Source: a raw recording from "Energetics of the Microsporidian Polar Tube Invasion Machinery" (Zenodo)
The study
The authors study the energetics of the polar tube, the invasion machinery of microsporidian parasites. In this experiment, live Anncaliia algerae spores are filmed in a polar tube firing (germination) assay in media with 0, 0.5, 1, 2, 3 or 4% methylcellulose, a thickener that raises the viscosity of the medium; 0% is the control.

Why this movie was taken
It is one of many recordings collected so that individual spores can be compared across viscosities. This is spore 10 of the 0.5% condition. One greyscale channel of high-speed transmitted light (exact contrast method uncertain); there is no label, and brightness reflects refraction and focus. Single panel, 59.0 x 31.7 µm, 0.1524 µm per pixel; 196 frames, 7.59 ms apart (about 132 per second), 0 to 1.48 s; even spacing is assumed. Time 0 is the clip start; the germination trigger, its timing and the temperature are unknown. The authors cropped the clip in space and time around one spore, but the record does not say which one; other spores and their tubes may be in view. Frames were lightly smoothed, with one fixed contrast curve boosting faint detail.

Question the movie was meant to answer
How does a spore's polar tube behave over time in 0.5% methylcellulose: does it fire in this clip, and if so when, how fast, how far and along what path?

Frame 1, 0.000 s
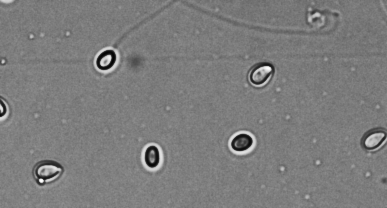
These are spores of *Anncaliia algerae*, a microsporidian parasite that has to deliver its contents into a host cell. Inside each thick wall, a polar tube lies coiled around the infectious sporoplasm, with its front end held at an anchoring disc beneath the thin apical wall. From other work, a germination trigger is thought to raise internal pressure, probably by water entry and posterior vacuole swelling. The wall ruptures at the apex and the tube shoots out, probably turning inside out as it lengthens, and the sporoplasm squeezes through it. In this species the tube can reach roughly 100 µm, usually within a second or two. Methylcellulose at 0.5% raises drag outside the tube, testing how external viscosity affects firing.

Several spores, each about 4 µm long, show no attached tube in this frame and may still be loaded. Differences in their interior brightness could reflect focus and tilt as much as content, so brightness alone cannot separate loaded from spent spores. Firing has already happened elsewhere: a tube runs from the apex of one spore out of view, and another stretch, possibly the same tube, returns and ends beside a granular body that is probably discharged sporoplasm. A fainter tube-like line crosses the field, apparently out of focus. One frame cannot show whether anything is still extending.

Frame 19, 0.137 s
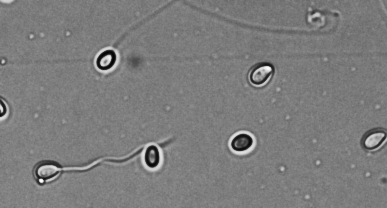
The spore with the small bright granule at its rear, still loaded at the start, has fired: the polar tube broke out of its apex between 0.076 and 0.083 s. The tube was between 1 and 2 µm long at 0.083 s, about 4 µm at 0.091 s, 12 µm at 0.114 s and 18 µm at 0.137 s, an advance of roughly 300-400 µm/s and then slightly less, measured in projection. This suggests stored pressure is released abruptly once the apex gives way; the pressure itself is not visible.

The first bends near the spore stay put while new length appears beyond them, which fits eversion at the tip better than a rigid tube pushed from behind. The far end swings sideways before settling into a wavy path past a neighbouring spore, which does not move. Drag and uneven eversion probably both steer it. The firing spore barely recoils. Its interior stays pale, but the dark mottling near its rear disperses as the tube leaves, so its contents are already rearranging; neighbouring spores show no such change. No sporoplasm has emerged.

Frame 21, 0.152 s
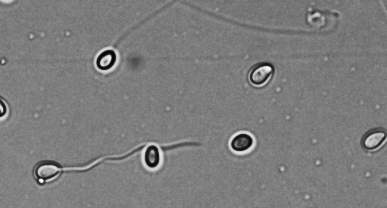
The polar tube is still being driven out at close to its earlier pace, its tip gaining about 4.4 µm in 15 ms (roughly 290 µm/s in projection) to reach about 22 µm. Most of that gain came in the first half of the interval. Because the tip also swung sideways then, the unevenness may reflect bending, tilt or motion blur as much as a real pause, so this is not yet clear slowing.

The newest stretch, beyond the neighbouring spore, swung from an oblique course to a flatter, gently arched one, while the older bends toward the firing spore largely kept their place. Fresh tube thus seems flexible, and its path is probably set within milliseconds by drag and forces near the tip; the stable older part again favours eversion. Its darker appearance there probably means a different depth, so true length may be slightly greater.

The firing spore stays put and pale inside, and no sporoplasm has appeared at the tip.

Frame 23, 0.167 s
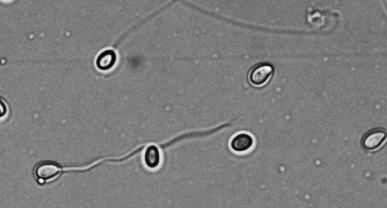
The polar tube is still being driven out at full pace. It gains about 6 µm in 15 ms (roughly 400 µm/s in projection) and reaches about 28 µm, passing beside a second neighbouring spore without moving it. The uneven advance in the previous interval therefore was not the start of sustained slowing. Enough driving force evidently remains to overcome drag in 0.5% methylcellulose, although the pressure itself is not visible.

The stretch beyond the first neighbour swung sideways again, by nearly 2 µm at the former tip, and became a rising wave. My earlier suggestion that its path is set within milliseconds was too strong: the last several micrometres stay mobile while the older bends nearer the firing spore hold still. Fresh tube may be bending under tip forces and drag, with the older part perhaps steadied by the surface or the first neighbour. The faint, narrow tip probably reflects motion or tilt.

The firing spore remains pale and filled-looking, and no sporoplasm has emerged.

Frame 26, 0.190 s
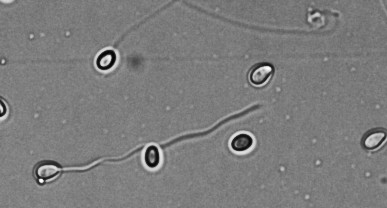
The polar tube is still lengthening, but its advance has begun to slow. After one more fast step it gains only about 1.5 µm and then 1.1 µm per 7.6 ms, so projected speed falls from nearly 400 to roughly 150-200 µm/s and its length reaches about 33-34 µm. Two slow steps in a row suggest real deceleration, probably because driving pressure is falling while internal and external friction grow with length. The tip could also be tilting out of the focal plane, which would shorten its projected gain.

The far stretch swings to a steeper course during the fast step, then largely holds still while new tube appears beyond it. The point where the tip lay at 0.175 s remains on the tube's path, which again favours eversion at the tip. Sideways motion fades along with speed, as expected if thrust at the tip drives the bending.

The firing spore does not move, but a faint darker crescent is starting to form at the rear of its pale interior. No sporoplasm has emerged.

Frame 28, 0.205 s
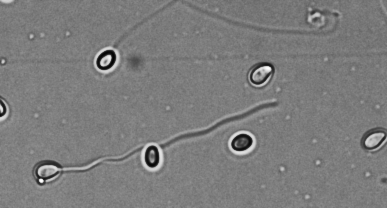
The polar tube is still everting, but at the slower pace that began in the last interval. It adds about 1.6 µm and then 1.1 µm in successive 7.6 ms steps, averaging about 175 µm/s in projection, under half its peak, and reaches about 36 µm. Four slow steps in a row make the deceleration more convincing. The end of the tube stays dark and fairly sharp, which makes a steep tilt out of focus less likely, though not impossible. The tube has not stalled, so some driving force evidently remains; probably pressure is falling while resistance grows with length.

The new tube takes a flatter course past the spore ahead, without touching it. The existing path shifts by only a few tenths of a micrometre, and the former tip site stays almost on it, so growth still looks confined to the tip. The weaker sideways motion again accompanies slower advance.

The firing spore stays largely pale, with a dark crescent now distinct at its rear. Its contents are being displaced or its posterior vacuole is changing; transmitted light cannot say which. No sporoplasm has emerged.

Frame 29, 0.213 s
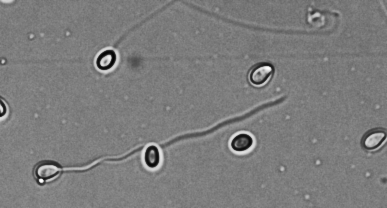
The polar tube is still everting, and the earlier slowdown has not deepened. Its tip gains about 1.6 µm in this 7.6 ms step, roughly 210 µm/s in projection, bringing the length to about 38 µm. That is similar to the faster of the recent slow steps and still well below the early peak, so advance seems to have settled into a slower but sustained phase. Probably enough pressure remains to keep tube feeding through, although one step cannot separate a plateau from frame-to-frame variation.

The newest tube turns from its flatter course into a steeper rise. Just behind it, the last couple of micrometres straighten by only a few tenths of a micrometre, while the older bends hold their place. This again suggests a short flexible zone behind an everting tip. The narrower, tapered end could be tilt or motion blur.

The firing spore keeps its pale interior, and no sporoplasm has emerged.

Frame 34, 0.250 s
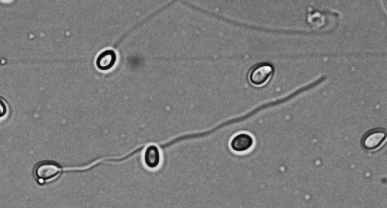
The polar tube is still everting in its slower phase, but this longer interval suggests a gradual decline rather than a true plateau. It adds about 7 µm in 38 ms, averaging roughly 185 µm/s in projection, and reaches about 45 µm. The first two steps gain about 1.6-1.8 µm each and the last three nearer 1-1.5 µm. The decline is modest for such small steps, but it fits driving pressure running down while friction grows with length. The tube neither stalls nor reverses.

The tip first takes a flatter course, then climbs more steeply after passing the spore beside it, which does not move. The newest few micrometres shift sideways by up to about half a micrometre and straighten. Tube some 20 µm farther back, between the two neighbouring spores, also bows by about 0.3 µm, while the bends closest to the firing spore stay fixed. New length still appears at the tip, which favours eversion there, but the flexible zone is longer than the newest tube alone.

The dark crescent inside the firing spore has become a curved patch, though most of the interior still looks pale. No sporoplasm has emerged, and any cargo movement inside the tube is not resolved.

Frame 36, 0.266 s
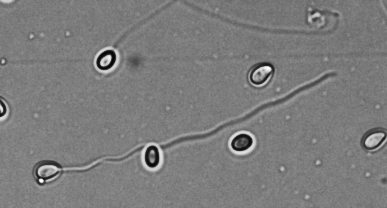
The polar tube is still everting but has slowed again. Its tip adds about 0.9 µm and then 0.7 µm in successive 7.6 ms steps, averaging roughly 100 µm/s in projection, a little over half the pace of the last interval and about a quarter of the early peak. The length is now about 47 µm. Each step is only slightly larger than the tip-reading error, but both fall at or below the slowest recent steps. Driving pressure may be running down while friction along a longer tube grows. A tilt of the tip out of focus could exaggerate the slowing, especially as the last micrometre looks thin and faint.

The newest tube turns from its steep rise into a flatter course, while the former tip site stays almost on the path. Some of the drive may be going into bending: in these 15 ms the older stretch between the two neighbouring spores, about 20 µm behind the tip, bows sideways by 0.2-0.3 µm. The tube closest to the firing spore holds still. The spore's interior remains mostly pale around its dark curved patch, and no sporoplasm has emerged.

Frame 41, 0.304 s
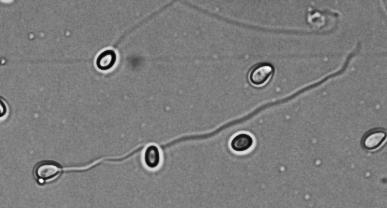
The polar tube is still everting and has picked up again. It adds about 6 µm in 38 ms, averaging roughly 165 µm/s in projection, and reaches about 53 µm. The two very short steps in the last note therefore overstated the slowing; they may have come from tip tilt, reading error or drive lost to bending. The longer trend is a gentle decline from about 185 µm/s, which still fits falling pressure and growing friction, though the difference is small.

Fresh tube first follows an oblique, wavy course, then in the last step its final few micrometres swing by about 1 µm into a much steeper climb, sharpening the bend behind them. No visible obstacle sits there, so tip thrust against drag, or uneven eversion, is a plausible cause. The older path creeps sideways by about 0.2-0.3 µm as far as 20 µm behind the tip, while the part nearest the firing spore stays fixed. The tip passes the faint out-of-focus line without moving it, probably at another depth.

The firing spore keeps a mostly pale interior with its dark curved patch, and no sporoplasm has emerged.

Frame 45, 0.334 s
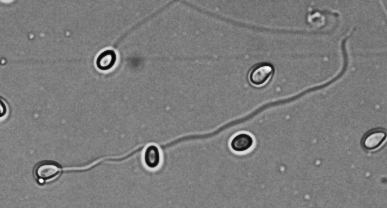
The polar tube is still being driven out, but more of its motion now goes into bending than into forward advance. Its projected length grows by only about 2.5 µm in 30 ms (roughly 80 µm/s), to about 55-56 µm. The first two steps add about 1 µm each and the last two very little. This could mark a sharp fall in driving force, but the last 2-3 µm abruptly turn thin and faint in the final step, so growth out of focus or rapid motion may hide real gain.

The far stretch bows sideways by about 2 µm, leaving the former tip site well off the path, while the sharp bend becomes a rounder curve that pushes outward by about half a micrometre. Thrust meeting drag at the tip may be buckling this flexible tube. The strongest motion is in the last 10 µm or so, and here the path alone does not favour tip eversion.

The tube nearer the spore holds still. Inside the firing spore the dark curved patch has spread, so contents there are probably still moving, but no sporoplasm has emerged.

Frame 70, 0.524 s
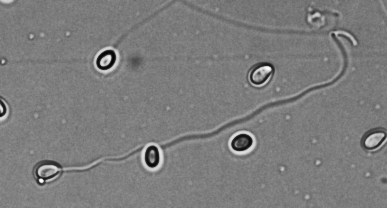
The polar tube is nearing the end of its extension. Its projected length grows by only about 3 µm in 190 ms, averaging roughly 15 µm/s, to about 58-59 µm. Most of that comes before 0.463 s, and the last steps add only a few tenths of a micrometre. The late slowing at 0.334 s was therefore probably largely real, with driving pressure nearly balanced by friction and drag.

By 0.349 s the front had turned sharply back, and the part beyond the turn then lengthens to over 4 µm as a curved hook. The hook's contrast flips and a dark spot marks the turn, so the tube probably runs steeply through depth there, hiding some true length. The front may have buckled under its own thrust or struck a surface; neither is visible. A J-shaped hook is known at the tip of extruded A. algerae tubes (PMC10468886), so a collision is not needed. It overlaps the old tube's end in projection, but contact is unclear. The turn also drifts by nearly 1 µm while older tube holds still.

The firing spore stays mostly pale around its dark curved patch, and no sporoplasm has emerged.

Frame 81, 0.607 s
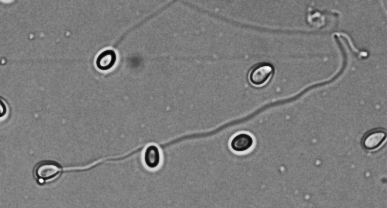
The polar tube has nearly finished everting and may be starting to release its cargo. Until 0.592 s the hook's end creeps only about 0.7 µm in 68 ms (roughly 10 µm/s in projection), continuing the near-stall. At 0.599 and 0.607 s a compact, refractile body about 1-1.5 µm across sits at the end, roughly 1.4 µm beyond the former tip, and the hook changes from a smooth arc to a thinner-looking S.

The change reaches well beyond the tip. By 0.607 s the long stretch of tube behind the hook has lost about 5% of its contrast, the last bend has shifted, and the dark patch inside the firing spore has deepened slightly, while neighbouring spores look the same. A tip merely tilting toward the viewer would not do this. Pressure in the tube probably fell as the tip opened and some material left, about half a second after firing began, although the material is too small to identify as sporoplasm. Frames near this moment may be stored slightly out of sequence, so its timing is uncertain. Later swelling of the body would be the test.

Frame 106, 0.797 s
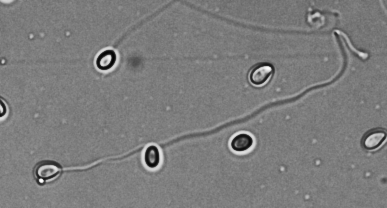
The polar tube makes one abrupt transition in this interval, most simply read as its tip opening and releasing some cargo about 0.6 s after firing began. As recorded, the plain arc returns at 0.615 s, the refractile body reappears in single frames at 0.653 and 0.691 s, and a club is present in every frame from 0.706 s. A real to-and-fro would have to reset the hook, the whole tube and the spore's contents within one frame each time. More probably a few frames are stored out of sequence.

Ordered by shape, the frames tell a smooth story. The hook creeps out by about 1 µm; then, within some 30 ms around 0.68-0.70 s, it straightens into an S, the body appears at its end and becomes a club about 1-1.2 µm wide. Over the same steps the tube behind it dims by about 10% and shifts by up to 0.3 µm, and the dark patch in the firing spore deepens. Neighbouring spores do not change. In a control spore without methylcellulose the tube also dims when the sporoplasm emerges, but there a bright round body swells at the tip within about 50 ms. Here the club does not swell by 0.797 s, so the release was probably partial.

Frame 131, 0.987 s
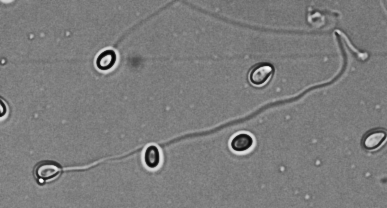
The polar tube has stopped extending, and the system is now nearly static. Over 190 ms the tip shows no net advance, drawing back by no more than about 0.1-0.2 µm, and the hook's S flattens toward a straight line. The waves in the older tube flatten by less than 0.1 µm. Eversion has therefore probably ended, and the tube is slowly relaxing rather than being driven.

The club at the tip has now persisted for about 280 ms. By 0.987 s it looks rounder and more lobed, perhaps 1.3-1.4 µm across, but that gain is close to the reading error. A small amount of sporoplasm held at an opened tip would fit; a slightly refocused end could add to the change in shape. Continued swelling would favour further cargo release.

The firing spore keeps its outline, while the dark curved patch inside extends a little farther toward the apex. The neighbours' interiors are unchanged, so focus is an unlikely cause and slow rearrangement of what remains inside is more likely.

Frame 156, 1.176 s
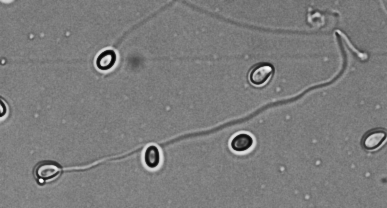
The polar tube remains fully extended and essentially motionless, which strengthens the view that eversion has ended. Over 190 ms the turn, the hook, now almost straight, and the older tube keep their places to within about 0.1 µm, with no visible recoil. The tube therefore holds its shape after the driving force has largely been spent, although weak residual pressure balanced by friction would look the same.

The club at the tip has now lasted about 470 ms but is no larger than before, so the slight rounding suggested at 0.987 s was not the start of progressive swelling. Steady sporoplasm outflow is not supported. A small amount of cargo held at the opening still fits, and the rest could be stalled or moving unseen inside the tube.

The firing spore keeps its outline, and its mottled interior changes very little. No neighbouring spore has fired.

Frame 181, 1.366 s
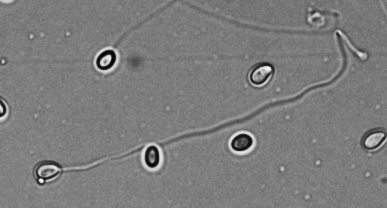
The polar tube has settled into a fixed, extended state about 1.3 s after firing began. Its turn and hook move by no more than about 0.2 µm over these 190 ms, and the remaining waves past the first neighbouring spore flatten by about 0.1 µm. This is slow relaxation without a clear recoil; any remaining pressure is evidently too small, or too well balanced by friction and the tube's stiffness, to drive it.

The club at the tip has now lasted about 660 ms without growing or detaching. In other spores from this dataset the sporoplasm leaves as a swelling round body, so this spore probably has not delivered most of its cargo in view. The rest may be stalled inside the tube or still within the spore. The pale interior cannot settle this, because spores that have released their sporoplasm also look pale inside. The projected length of roughly 60 µm does not suggest incomplete firing, since replicate spores that released sporoplasm had tubes of about 55-65 µm. One spore cannot tie the outcome to methylcellulose.

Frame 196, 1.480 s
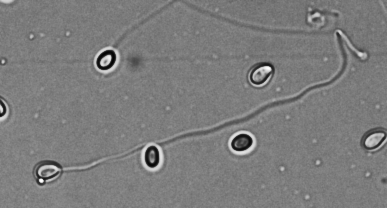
The polar tube stays fully extended and still to the end of the clip. Over these 114 ms its bends, turn and hook keep their places to within about 0.1 µm, and the club at the tip, now about 770 ms old, neither grows nor detaches. Residual pressure, if any, is evidently balanced by friction and the tube's own stiffness.

For the question asked, this spore did fire, between 0.076 and 0.083 s. The tube advanced at a peak near 400 µm/s, covered about half its final length in the first 0.1 s, then slowed and effectively stopped by about 0.5 s at roughly 60 µm in projection, along a wavy path ending in a sharp hook. That course fits a brief pressure release opposed by growing resistance, with eversion at the tip, although pressure was not measured.

Some cargo was probably released, because the club appeared as the tube dimmed and the spore's interior shifted, but a full round sporoplasm was not delivered in view. The rest could be stalled or emerge later. The part played by methylcellulose needs comparison with other spores.

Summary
A microsporidian spore stores its polar tube as a coil and, from other work, fires it under internal pressure to carry sporoplasm into a host. Here one *A. algerae* spore, intact at 0.000 s, broke open at its apex between 0.076 and 0.083 s. Its tube advanced at up to about 400 µm/s in projection, reaching 33-34 µm by 0.190 s and 53 µm by 0.304 s. New length appeared beyond older bends, which supports eversion at the tip, while tube as far as 20 µm behind the tip stayed slightly flexible. From about 0.19 s the advance slowed, probably because pressure fell as friction grew. The front turned sharply back by 0.349 s and extension nearly stopped by 0.5 s. Around 0.68-0.70 s the hook straightened into an S and a small club appeared at its end, while the tube dimmed and the spore's interior shifted. This probably marks partial cargo release. By 1.480 s the tube was still extended at roughly 60 µm. The club had not swollen, and no other spore fired.

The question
The movie answers this clearly for firing and its timing, and partly for speed, distance and path. The spore is unfired at 0.076 s and has a tube at 0.083 s. The tube peaks near 400 µm/s, slows to about 165-185 µm/s around 0.21-0.30 s, and creeps at about 15 µm/s on average from 0.334 to 0.524 s. Its path is wavy past two spores, then steepens (0.304 s) and ends in a hook (0.349 to 1.480 s). Lengths are projections, so hidden depth makes them minimum estimates. Between about 0.60 and 0.71 s a few frames are probably stored out of sequence, so times there are uncertain by up to about 0.1 s. A review describes elongation, a static phase and then cargo emergence as the usual sequence (PMC10381864), and this spore fits the first two. Full delivery was not seen, and one spore cannot show what 0.5% methylcellulose changes.

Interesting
The tip, tube and spore changed together. As the club appeared, the tube behind the hook lost about 10% of its contrast and shifted by up to 0.3 µm, and the dark patch in the spore deepened. A control spore's tube also dims when its round sporoplasm emerges, so some cargo or pressure was probably released here too. My confidence is moderate; labelling sporoplasm nuclei and membranes, with longer recording, would show how much left.

The sharp turn came as advance collapsed. The tube may have buckled or struck a surface, or bending may have blocked eversion. A J-shaped hook is known in extruded *A. algerae* tubes (PMC10468886), and a control spore's tip also folded as it stalled, so the hook may be a common end state. My confidence is low to moderate; three-dimensional imaging across many spores could show which comes first.

The spore's interior rearranged from the moment of firing. Rear mottling dispersed within about 0.05 s, a dark curved patch formed by 0.21 s, and it kept spreading while neighbouring spores stayed constant. An expanding posterior vacuole or displaced sporoplasm could explain it. I am sure of the change, not its cause; a membrane label would test it.

